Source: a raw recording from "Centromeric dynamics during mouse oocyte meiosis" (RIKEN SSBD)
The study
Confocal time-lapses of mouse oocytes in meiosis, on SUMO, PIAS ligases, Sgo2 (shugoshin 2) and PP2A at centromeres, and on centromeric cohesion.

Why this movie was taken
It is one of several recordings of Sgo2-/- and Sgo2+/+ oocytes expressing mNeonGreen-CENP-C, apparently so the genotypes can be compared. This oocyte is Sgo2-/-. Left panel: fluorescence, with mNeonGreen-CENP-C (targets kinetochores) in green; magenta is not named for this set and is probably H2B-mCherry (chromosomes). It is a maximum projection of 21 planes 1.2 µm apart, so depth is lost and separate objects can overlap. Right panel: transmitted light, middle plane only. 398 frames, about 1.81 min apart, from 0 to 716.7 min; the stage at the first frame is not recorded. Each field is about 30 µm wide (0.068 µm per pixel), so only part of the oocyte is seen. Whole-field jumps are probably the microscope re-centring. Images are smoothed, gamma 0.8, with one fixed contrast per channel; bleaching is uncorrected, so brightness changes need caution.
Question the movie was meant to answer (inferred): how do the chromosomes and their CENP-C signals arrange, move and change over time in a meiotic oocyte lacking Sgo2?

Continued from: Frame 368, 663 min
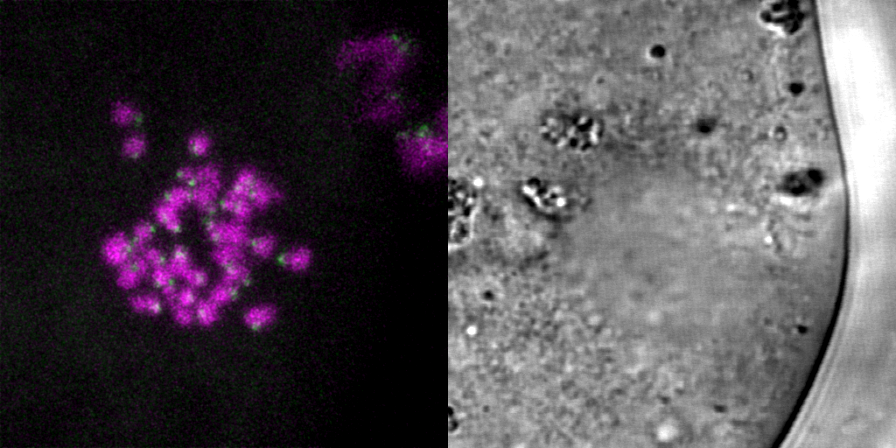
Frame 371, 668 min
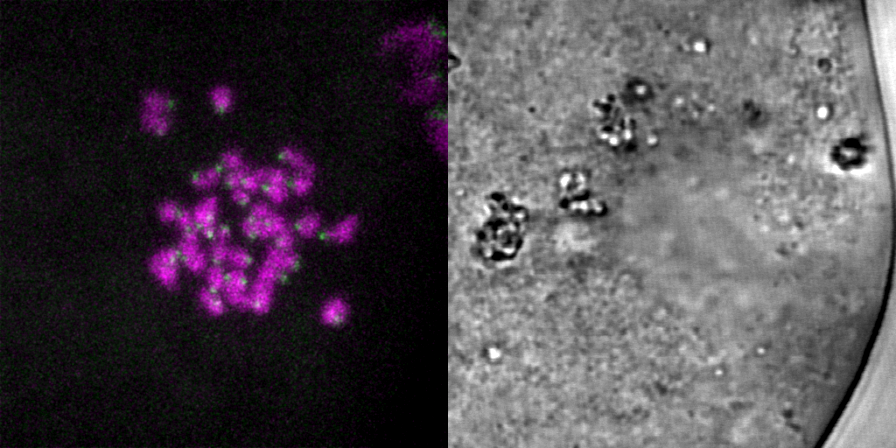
The oocyte keeps its retained chromosomes in a disordered metaphase II-like state, and more isolated bodies are moving away from the array without two sets parting. Discounting the drift shared by array and cortex, a lone body on the flank of the array, roughly at right angles to the direction of the presumed polar body, moved from about 6 to 8 µm from the array's centre. One on the nearly opposite side moved from about 6.5 to 9 µm. The first body's CENP-C focus faces inward by 668 min, so its kinetochore is not leading this movement; microtubules pushing its arms may contribute. Outward shifts on opposite sides could also come from the spindle tilting and exposing chromatids near both poles.

The cortex-side rod kept its distance while its outline lengthened, its CENP-C focus still inward and its arm trailing, suggesting a continuing pull on the kinetochore. The two outermost bodies now overlap in projection, which does not show sister pairing. The array's hollow narrowed to a slit by 666 min, then broke into irregular gaps, while overall width stayed near 12 µm.

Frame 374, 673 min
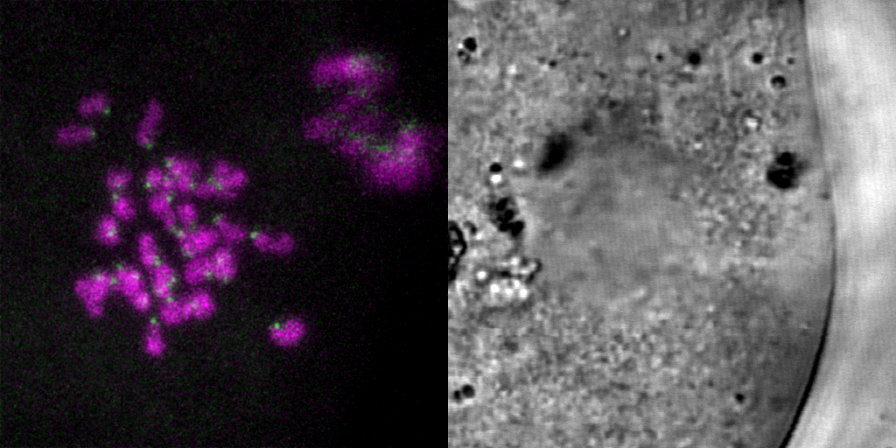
The oocyte's array is loosening further without dividing, and its outlying bodies now look like single chromatids. Mouse chromosomes carry the centromere at one end, so a lone chromatid should be a rod with one terminal kinetochore. The overlapping outer pair separated by 670 min into two rods about 2.7 µm apart, each with one resolvable CENP-C focus at its inner end. Their neighbour and the cortex-side rod show the same form, as does a new rod emerging from the array's edge at 672 min, and the opposite outlier carries one inward focus. Several lengthened from rounded outlines, supporting the earlier idea that such bodies were rods seen end-on.

Inward kinetochores with trailing arms fit a microtubule pull toward the spindle interior, yet these rods are not gathering: the opposite outlier moved from about 8 to 9.5 µm from the array's centre, while the neighbour came only slightly closer. Some turning probably contributes, since the focal cytoplasm changed and more presumed polar body chromatin appeared. The main array stays near 11 to 12 µm across.

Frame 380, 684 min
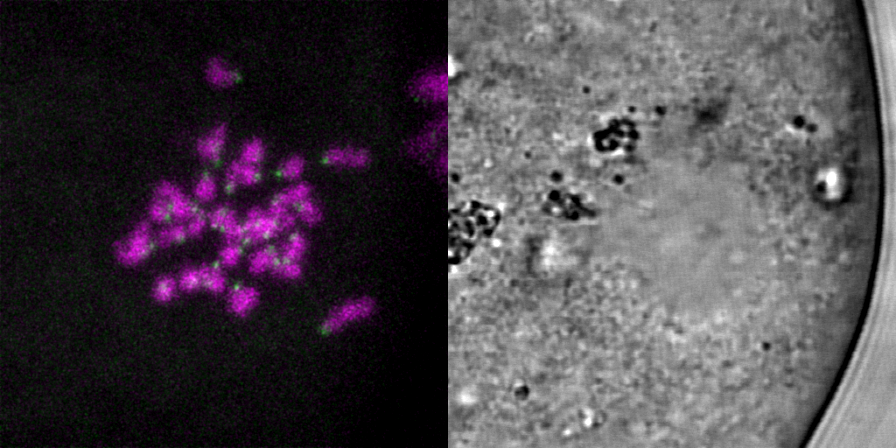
The oocyte stays in its disordered metaphase II-like state, recapturing some rods while others stay stranded, and no two sets part. By 677 min the array had taken in three rods: the neighbour of the outer pair, the cortex-side rod and one on the side away from the polar body. The neighbour and cortex-side rod had inward CENP-C foci, so a kinetochore-led pull is plausible. A rod stood off near the cortex again by 684 min, its CENP-C still inward, so incorporation was not lasting, though its identity is uncertain.

The opposite outlier stayed about 10 to 11.5 µm from the array's centre. By 684 min it was a rod about 4 µm long with CENP-C at one end, no longer aimed straight at the array. The remaining outer-pair rod also carries its focus sideways; its partner probably neared the array after 681 min. Attachment near different poles could explain this, but the focal cytoplasm changed around 682 min, so turning probably contributed.

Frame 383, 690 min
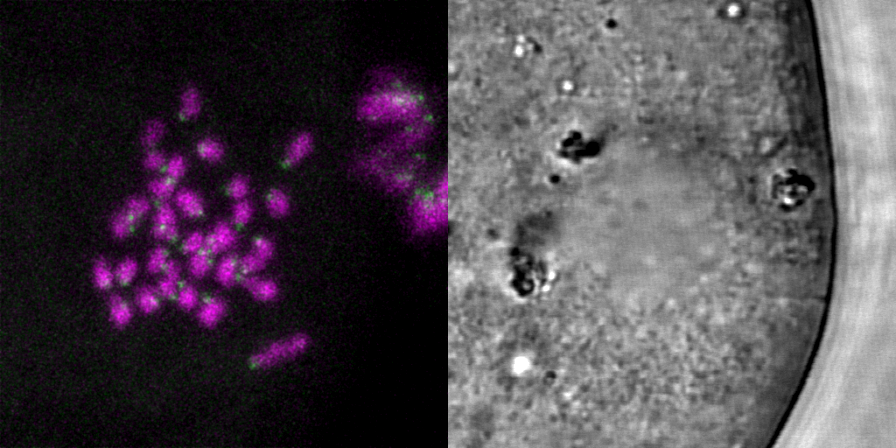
The oocyte stays in its disordered metaphase II-like state, and its array has spread into mostly separate bodies without enlarging overall. The span stays near 13 to 14 µm as gaps open between neighbours, so this is not anaphase II. By 690 min roughly 30 bodies seem resolvable, the clearest count so far and well above the 20 expected if sisters were paired. This strengthens the case for lost centromeric cohesion, though some bodies still overlap. Many look rounded, probably rods seen end-on, and the focal cytoplasm changed as more presumed polar body chromatin appeared, so turning probably helped separate them.

The remaining outer-pair rod swung its CENP-C focus from sideways to inward by 688 min, and came from about 10 to 9 µm from the array's centre. A new microtubule attachment could explain both. The cortex-side rod also pivoted, its focus still inward, but came no closer. The opposite rod remains stranded near 10 µm, its single focus still not aimed straight at the array.

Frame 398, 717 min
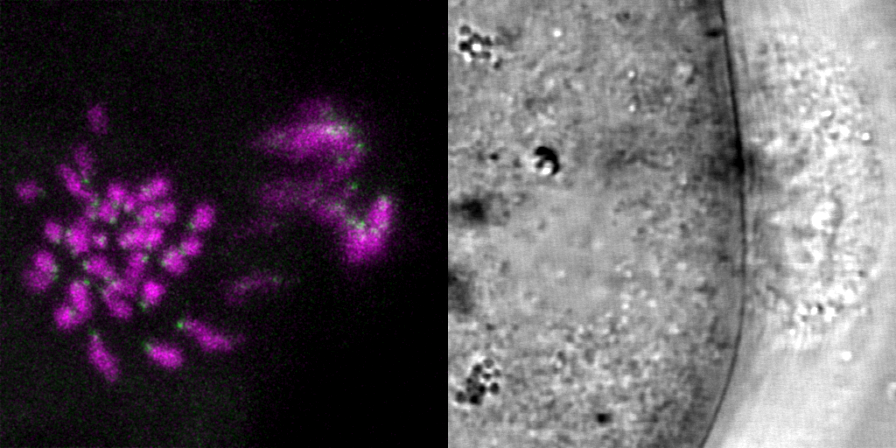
The oocyte ends the recording in the same disordered metaphase II-like state, about five hours after anaphase I, with no plate and no anaphase II. The array opened around a hollow near 704 to 708 min and closed again by 717 min, while its main part stayed near 12 to 13 µm across.

The stranded rod pivoted so that its one CENP-C focus faced the array by 699 min, close to the edge, as if its kinetochore had gained an inward-pulling attachment, yet it was not absorbed. Other bodies left the same edge from about 704 min. By 717 min three rods stand there, each with one resolvable focus inward. A faint rod nearer the cortex carries its focus outward, perhaps attached elsewhere.

A granular body outside the cortex now overlaps the second chromatin mass, supporting its identity as polar body; its appearance suggests turning or refocusing.

Overall, homologues separated without Sgo2, and sisters probably then lost cohesion, although individual sister pairs were never tracked.

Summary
In meiosis I, crossovers and arm cohesion hold homologues together while microtubules pull their kinetochores toward opposite poles. Here the bivalents began condensed and scattered (0 min), stretched and bi-oriented from 45 to 90 min, and formed a plate by about 135 min. The plate then appeared as a spaced disc, probably because the spindle turned end-on, before returning to a side view from about 330 min. Homologues separated from about 413 to 417 min, with CENP-C leading on poleward faces and arms trailing. One set left the field, probably toward the first polar body. Diffuse CENP-C signal spread over chromatin from anaphase onset and left again between about 485 and 529 min.

The retained set stayed condensed, then from about 500 min spread into rods on what is probably a second spindle. From 529 to 717 min it formed no stable plate: rods left and rejoined the array, but no two sets parted. This is expected if Rec8 at centromeres lost its Sgo2–PP2A protection, was cleaved at anaphase I, and left chromatids unable to bi-orient. In other work, mouse oocytes with Sgo2 that cannot bind PP2A lose centromeric cohesion at the first division [PMC3816256].

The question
The movie answers much of it. Without Sgo2, bivalents aligned and homologues separated (90, 135, 413–422 min), then the retained chromosomes stayed disordered (529–717 min). CENP-C changed from signals at both ends of bivalents to mostly one resolvable focus per rod, best seen at 673 and 717 min. With roughly 30 bodies resolvable at 690 min, against 20 expected for paired sisters, premature sister separation is likely.

The one Sgo2+/+ recording examined here that reached meiosis II supports a mutant defect: that oocyte formed a plate about 150 min after anaphase I, whereas this one had none after 300. Sgo2+/+ anaphase sets also show close CENP-C pairs that are not evident here.

It is not proven. Crowding could hide sisters at anaphase I, no pair was tracked, projection and spindle turning limit counts, and that control is from another session. Of two other Sgo2-/- oocytes examined, one stayed in metaphase I for all 717 min and one divided only near 570 min, too late to show meiosis II. Such delays fit reported slow checkpoint silencing without Sgo2 [PMC3816256], though starting stages are unknown.

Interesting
1. Some rods stayed about 10 µm from the array for many minutes even with CENP-C facing it (657–699 min). They may have weak attachments or sit near a pole, with arms pushed outward. Their isolation is fairly certain; the cause is not. Labelled microtubules and poles, with three-dimensional tracking, would test this.

2. Diffuse CENP-C-channel patches flanked the meiosis I plate, disappearing and returning with its apparent rotation (90–330 min). Similar patches flank Sgo2+/+ plates, so they do not depend on Sgo2 loss. They may be pole-associated material; confidence is moderate for location, low for identity. Pole markers and an unfused mNeonGreen control would distinguish CENP-C from tag or autofluorescence.

3. Diffuse CENP-C-channel signal on chromatin, relative to the chromatin marker, rose more than threefold from 417 to about 460 min and fell back by 529, most steeply from 500 to 515. Neither compaction, spreading nor bleaching explains this. It rises at anaphase I in both genotypes, and the fall also occurs in the Sgo2+/+ oocyte followed into meiosis II. CENP-C probably binds chromatin transiently while Cdk1 activity is low. Confidence is high for the signal, moderate for the cause. A Cdk1 activity reporter or inhibitor, with an unfused mNeonGreen control, would test it.

